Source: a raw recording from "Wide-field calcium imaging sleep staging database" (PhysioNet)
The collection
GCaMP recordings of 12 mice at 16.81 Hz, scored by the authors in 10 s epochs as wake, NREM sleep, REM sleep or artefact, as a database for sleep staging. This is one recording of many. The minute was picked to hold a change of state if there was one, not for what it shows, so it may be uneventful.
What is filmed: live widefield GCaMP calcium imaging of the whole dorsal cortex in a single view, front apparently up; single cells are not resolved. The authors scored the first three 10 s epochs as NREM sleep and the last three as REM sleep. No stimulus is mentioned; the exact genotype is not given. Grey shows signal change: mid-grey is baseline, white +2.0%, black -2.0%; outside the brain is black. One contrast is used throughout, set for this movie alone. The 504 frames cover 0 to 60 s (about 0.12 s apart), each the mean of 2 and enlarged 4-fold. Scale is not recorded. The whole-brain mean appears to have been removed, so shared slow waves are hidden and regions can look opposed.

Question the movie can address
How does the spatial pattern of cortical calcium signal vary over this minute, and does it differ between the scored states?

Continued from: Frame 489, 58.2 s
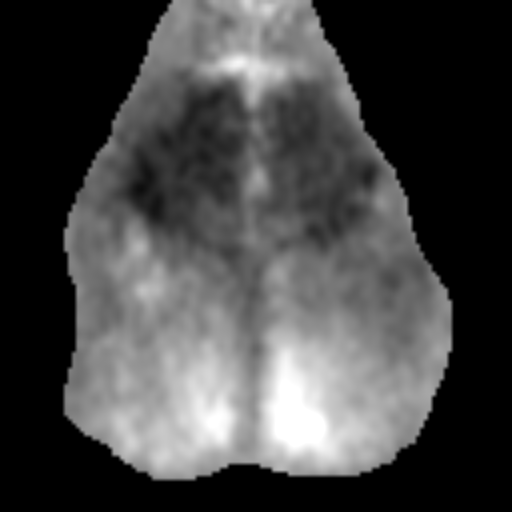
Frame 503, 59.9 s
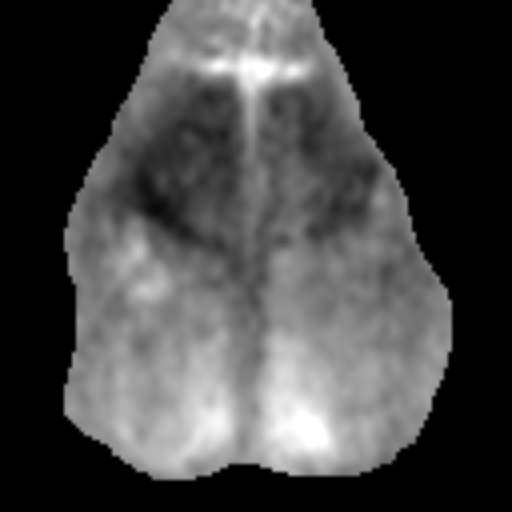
Retrosplenial and medial visual cortex keeps firing to the end of this scored REM minute, but the activity is waning. Its bright core is broad on both sides at 58.8 s, then weakens and narrows by 59.9 s, still stronger opposite the lateral patch. Parietal cortex opposite the patch rises at 59.0 s, dips by 59.3 s and recovers, so recruitment around the core remains brief. Both motor areas stay low but ease from 59.6 s, so a lessening of the subtracted contrast could account for part of the posterior decline.

The sinus and its frontal branches are bright again, and the oblique line is dark at 58.8 s, so these fixed structures do not change together and still limit what can be read beside them.

Over the minute, motor lows and parietal swings occur in both states, although the fast parietal swings opposite the patch shrink by about 40% after roughly 40 s. What distinguishes late REM is retrosplenial activity held for about nine seconds, perhaps through cholinergic or thalamic drive. It emerged well after the scored boundary, which suggests a gradual passage from NREM into full REM, but one transition cannot establish a rule.

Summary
Cortical neurons admit calcium when they fire, so GCaMP reports pooled regional activity, here relative to the brain-wide average. Thalamic, callosal and local connections probably coordinate regions, while state-dependent neuromodulation changes how they engage.

In scored NREM (0–30 s), motor and sensorimotor cortex repeatedly fell below average and recovered, often unequally between hemispheres. Motor cortex was low at 7.6, 12.6 and 17.2 s and lowest near 19.3 s (about -0.9%); later lows, as at 26.6 s, lay farther back in somatosensory and parietal cortex. Activity came nearer average between them, as at 24.1 s. At 17.1 s retrosplenial cortex in one hemisphere burst, and parietal cortex followed. Local down states could contribute, but the shared slow wave was removed.

The pattern did not change abruptly at 30 s. Motor cortex briefly rose above average at 36.5 s, and parietal cortex in one hemisphere burst at 37.0 s, with activity spreading toward retrosplenial and visual cortex by 37.5 s. Somatosensory cortex stayed mostly low from 43.4 to 48.8 s. Retrosplenial cortex climbed from about +0.3% to +1.0% between 50.0 and 50.6 s and stayed at or above that level to 59.9 s, recruiting visual and parietal cortex between about 54 and 56.5 s while motor cortex stayed largely low.

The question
The movie answers partly. The regional pattern clearly varies within each state, often in under a second: motor cortex is deeply low at 19.3 s but recovering by 20.3 s, and parietal cortex bursts at 37.0 s. The first ten seconds of scored REM overlap with NREM, sharing motor lows and fast parietal swings of similar size; those swings shrink by about 40% after roughly 40 s.

Late REM differs: paired retrosplenial strips at 50.6 s persist and extend into medial visual cortex, averaging at least +1.5% against +0.3% in NREM, whereas the posterior excess at 19.3 s was broader, weaker and brief. The difference is therefore between late REM and the rest, rather than a clean switch at 30 s. Two other recordings of this mouse also show retrosplenial cortex high and motor cortex low in REM, reversing after waking, and other mouse imaging reports the same REM pattern emerging gradually out of NREM [PMC9653484]. One transition, coarse scoring, mean removal and a display limit reached by the retrosplenial core prevent a general conclusion or measurement of absolute activity.

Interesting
1. Retrosplenial activation became sustained about 20 s after the scored boundary. REM may engage the cortex in stages, the scored onset may precede full REM, or this may be a phasic period within REM, when retrosplenial activation is stronger [PMC9653484]. I am confident of the delay here, not its cause. Aligning many transitions to EEG theta, eye movements, muscle tone and uncorrected GCaMP would test it.

2. Parietal cortex in the same hemisphere brightened at 17.2, 29.2, 29.9 and 37.0 s, at nearly one site. The event at 37.0 s spread from parietal to retrosplenial and visual cortex, but at 17.1 s retrosplenial cortex led by about a tenth of a second. The two areas may form a local circuit that either can ignite, in both states. I am fairly confident of the recurrence, less so of the direction at this frame rate. Faster event mapping and local silencing could separate cortical spread from staggered thalamic input.

3. The frontal sinus and its branches darkened for about three seconds near 37 s and, by nearly 2%, near 56.7 s, while lateral edges barely changed. Mean removal cannot produce that, so blood-volume changes, which are large in mouse sleep [PMC7758068], probably shape the map near vessels. My confidence in a vascular source is moderate. Reflectance imaging and a calcium-insensitive fluorophore would test this.

